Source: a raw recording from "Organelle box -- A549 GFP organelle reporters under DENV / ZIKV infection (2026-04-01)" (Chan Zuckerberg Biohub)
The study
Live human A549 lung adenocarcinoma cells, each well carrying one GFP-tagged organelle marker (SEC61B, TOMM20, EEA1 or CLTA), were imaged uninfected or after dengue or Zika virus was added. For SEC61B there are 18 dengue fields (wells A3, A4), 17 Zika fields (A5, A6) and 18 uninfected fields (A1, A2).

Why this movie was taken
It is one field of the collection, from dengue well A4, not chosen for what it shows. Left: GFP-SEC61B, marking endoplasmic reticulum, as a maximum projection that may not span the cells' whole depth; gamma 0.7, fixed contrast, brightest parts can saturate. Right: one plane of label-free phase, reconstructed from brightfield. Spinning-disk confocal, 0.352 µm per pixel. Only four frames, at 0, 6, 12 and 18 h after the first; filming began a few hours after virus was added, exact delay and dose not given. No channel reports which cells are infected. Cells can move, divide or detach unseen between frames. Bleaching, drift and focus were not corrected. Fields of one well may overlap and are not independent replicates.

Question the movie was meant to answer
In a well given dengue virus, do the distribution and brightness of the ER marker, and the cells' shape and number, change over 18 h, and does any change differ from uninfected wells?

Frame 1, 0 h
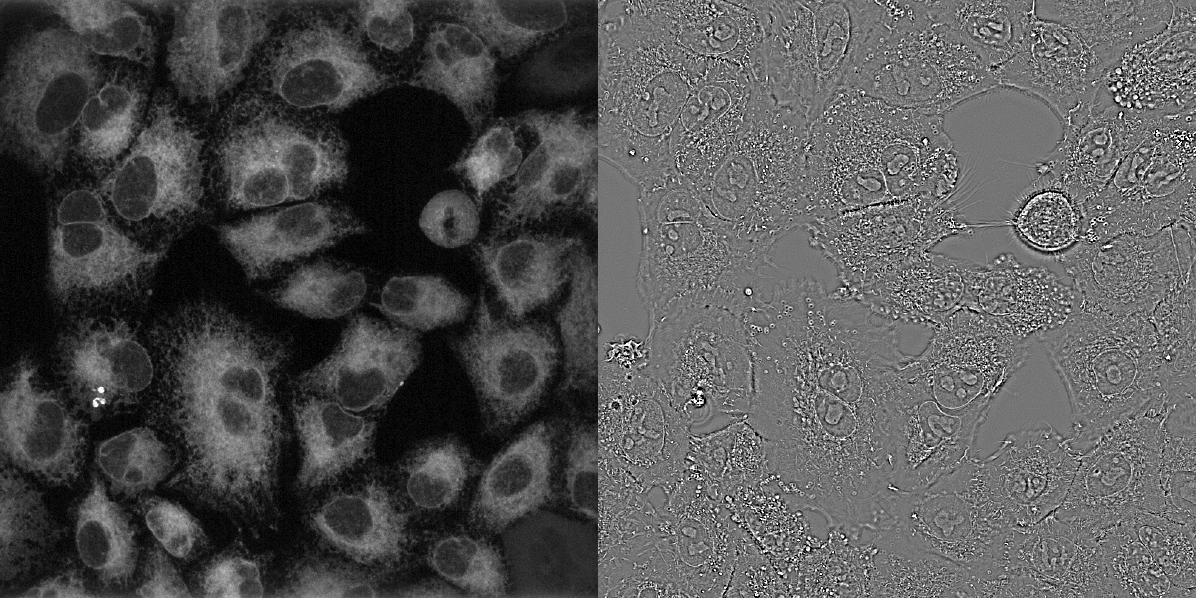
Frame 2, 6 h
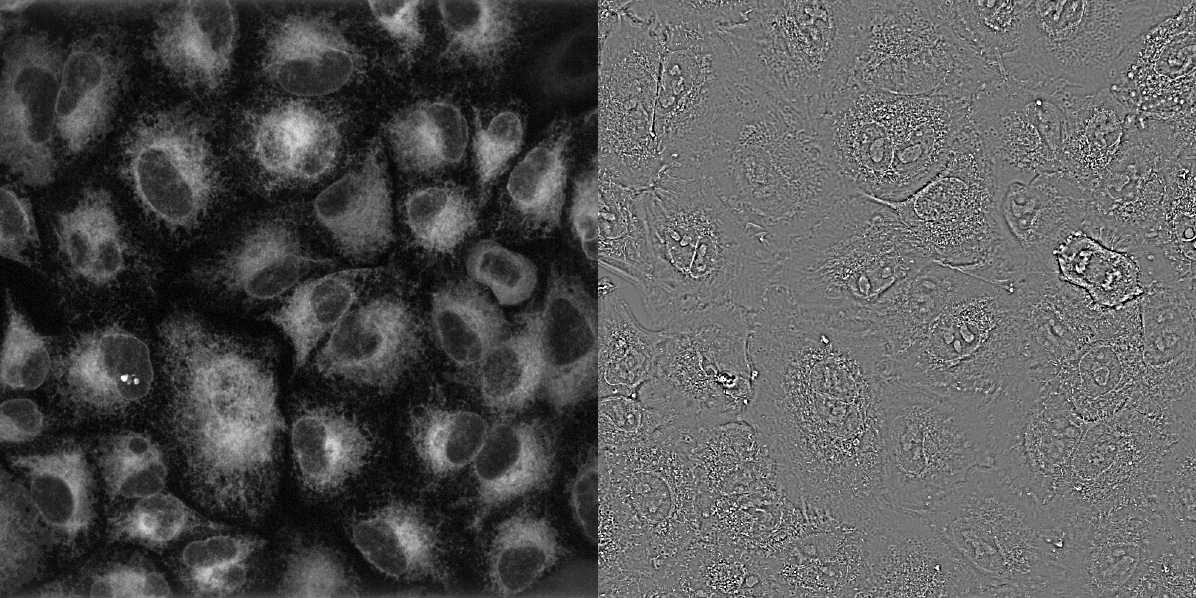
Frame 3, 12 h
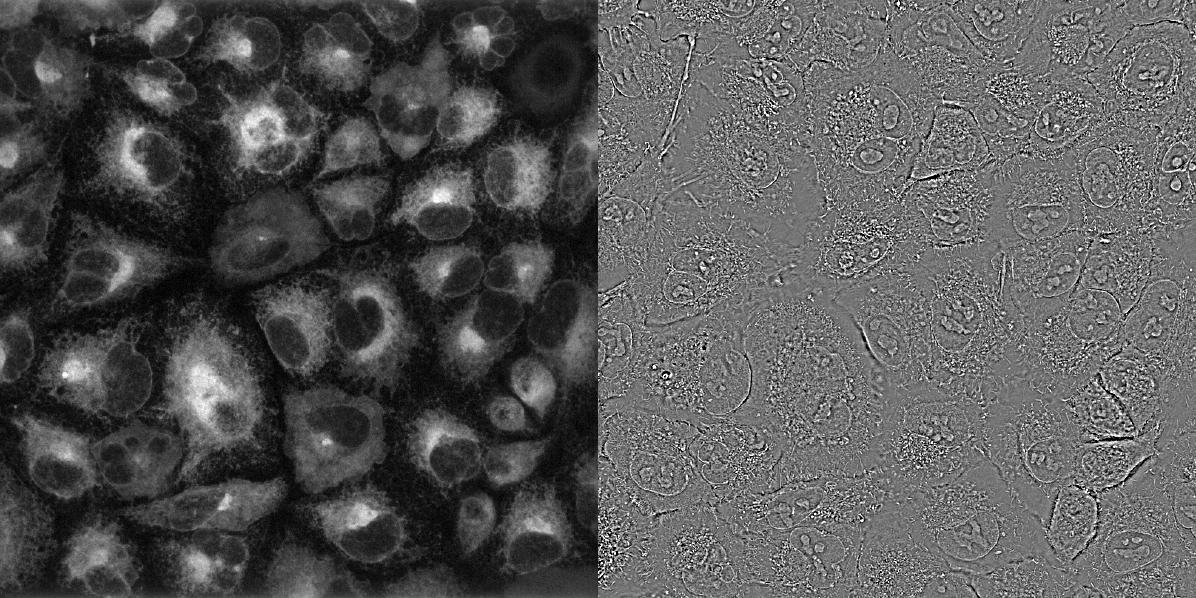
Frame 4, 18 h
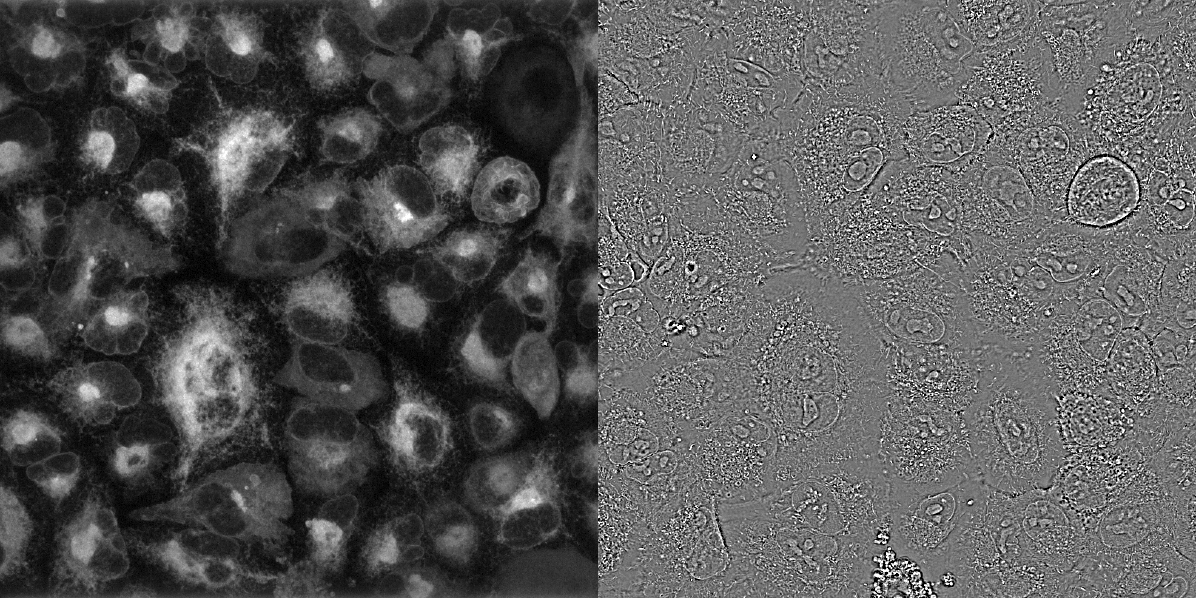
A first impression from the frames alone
SEC61B-marked ER condenses from graded crescents into compact juxtanuclear masses. In the frames, broad one-sided ER at 6 h is followed by sharply bounded bright masses at 12 and 18 h, with only sparse lace outside. The earlier counts put two uninfected fields far lower (6 of 39 and 7 of 48 at the end, against 34 of 47 here), and two other dengue fields form the same masses. Flaviviruses are known to gather ER near the nucleus, so a replication compartment is the likely reading. It is still worth following because a translocon subunit is enriched in the mass, which could mean either packed replication membrane or ordinary rough ER gathered around it. No cell here is shown to be infected.

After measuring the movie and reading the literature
Dengue-well cells gather their ER beside the nucleus
In two dengue wells, about half of sampled cell positions held a bright lump of ER marker beside the nucleus 18 hours into filming (17 of 32), against none of 32 in two uninfected wells, which fits what earlier papers already describe for dengue and Zika virus.

Two tests that would settle the cause cannot be run here: a viral marker (dsRNA or NS3) in the same cells, and z-stacks to remove thickness. What follows shows a redistribution of ER marker in dengue wells, not infection of any given cell.

In the dengue field most cells start with ER fading outward from the nucleus. By 12 h, and more at 18 h, many carry a compact bright lump of SEC61B pressed against or cupped by the nucleus, with thin lace beyond. I scored shuffled 18 h crops with the condition hidden, though I had already seen the fields. A clear mass was present at 9 of 16 positions in the main field, 8 of 16 in a field of the other dengue well, 5 of 16 and 1 of 16 in Zika fields, and 0 of 16 in each uninfected field: 17 of 32, 6 of 32, 0 of 32. With borderline crops these become 19, 9 and 2. So about half of the sampled dengue positions show it, fewer than the earlier 34 of 47.

The time course agrees. High-contrast peaks rose from 6 to 36 and 3 to 29 in dengue, against 5 to 6 and 7 to 6 in uninfected fields; a stricter detector gave 3 to 19 and 1 to 20 against 4 to 6 and 3 to 3. Some measurements are less friendly. The other dengue field plateaued after 12 h, and its median ratio at 18 h equals an uninfected field's at 0 h. Some Zika detector hits are droplets.

Could the raw data processing have produced this? Gamma was inverted, saturation is negligible and frames are distinct. A maximum projection does not sum depth, but it flattens z and may miss part of the cell, so thickness is only argued against: an equally covered uninfected field has 0 of 16 masses. Six-hour sampling hides how the lumps form. The fields were fixed by the list offered, one per well.

The best explanation, inferred, is the known gathering of ER into perinuclear replication regions. The nearest paper opened, PMC10754076, reports such compartments with viral proteins and dsRNA, live for Zika and in text for dengue. Sec61β-GFP density at dsRNA-positive ER is published for Zika (PMC7708840), and perinuclear ER rise in live dengue infection too (PMC9640912). What remains new is only the combination of this marker, dengue and live A549 cells. Whether the brightest part is replication membrane or packed rough ER stays open. Dose and infected fraction are unknown, so the weaker Zika signal cannot be read as virus biology. Real, repeated across two wells, and ordinary.

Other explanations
1. Ordinary rough ER packed around a SEC61B-poor replication core: about 0.3 as a description of the bright part; it is compatible with the main explanation and not exclusive of it. In Zika-infected U87 cells the Sec61β-dense crescent lies around a lower-intensity region and dsRNA overlapped dense ER, so that paper does not exclude it. Not resolvable here.
2. Crowding or thicker perinuclear cytoplasm: about 0.05. For: cells get denser. Against: uninfected2 is as covered (0.98) with 0/16 masses. A maximum projection does not add up thickness, but out-of-focus light could still add some; no z-stack test was possible.
3. General stress, dying cells or marker overexpression: about 0.08. For: an isolated bright or collapsed cell in uninfected2, droplets in Zika cells. Against: masses are in about half of sampled dengue positions, in attached cells.
4. Display, focus, saturation or bleaching artefact: under 0.02.
5. Well or passage difference unrelated to virus: about 0.05, because there are only 2 wells per condition; fields look alike at 0 h and then diverge.

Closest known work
Nearest: PMC10754076, opened, passages read. Flavivirus gathers ER into large bright perinuclear main replication compartments (50-300 µm²) with dsRNA and NS proteins and sparser ER around; live imaging from 16 hpi; over 80% of Zika-infected cells at 32 hpi; dengue reported likewise (text citing Fig. S2B-E, not seen). Same: form, place, live formation. Differs: HeLa in the passages read, RR-mNeonGreen marker, infection confirmed.
PMC7708840, opened, passages read: Sec61β-GFP and a lumenal marker form a dense central crescent, dsRNA-associated, in Zika-infected U87 cells at 48 h. Same: marker, perinuclear density. Differs: Zika, fixed, STED.
PMC9640912, opened, passages read: live dengue reporter, perinuclear ER intensity rises over 20 h, not in uninfected cells. Differs: another reporter, intensity rather than masses.
PMC3366941 and PMC8041242: not opened, openings only; early dengue ER rearrangement, and a review of flavivirus replication organelles.
Left as new: only the combination of SEC61B, dengue and live A549 cells; no new biology.

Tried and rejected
A detector for hazy, non-reticular SEC61B marked only GFP-poor cells and missed haze cells visible by eye, so it failed its positive control and is not evidence. The field-median ratio does not separate conditions in every field (DENV1_5 at 18 h equals uninfected1 at 0 h). Bright-pixel share at one time is dominated by a few bright cells; only its trend was used, and it also rose in ZIKV2_6 (12.7 to 18.2%). Lobed nuclei were not scored, since uninfected cells have them too. Four listed movies stayed unopened because of the five-movie limit.

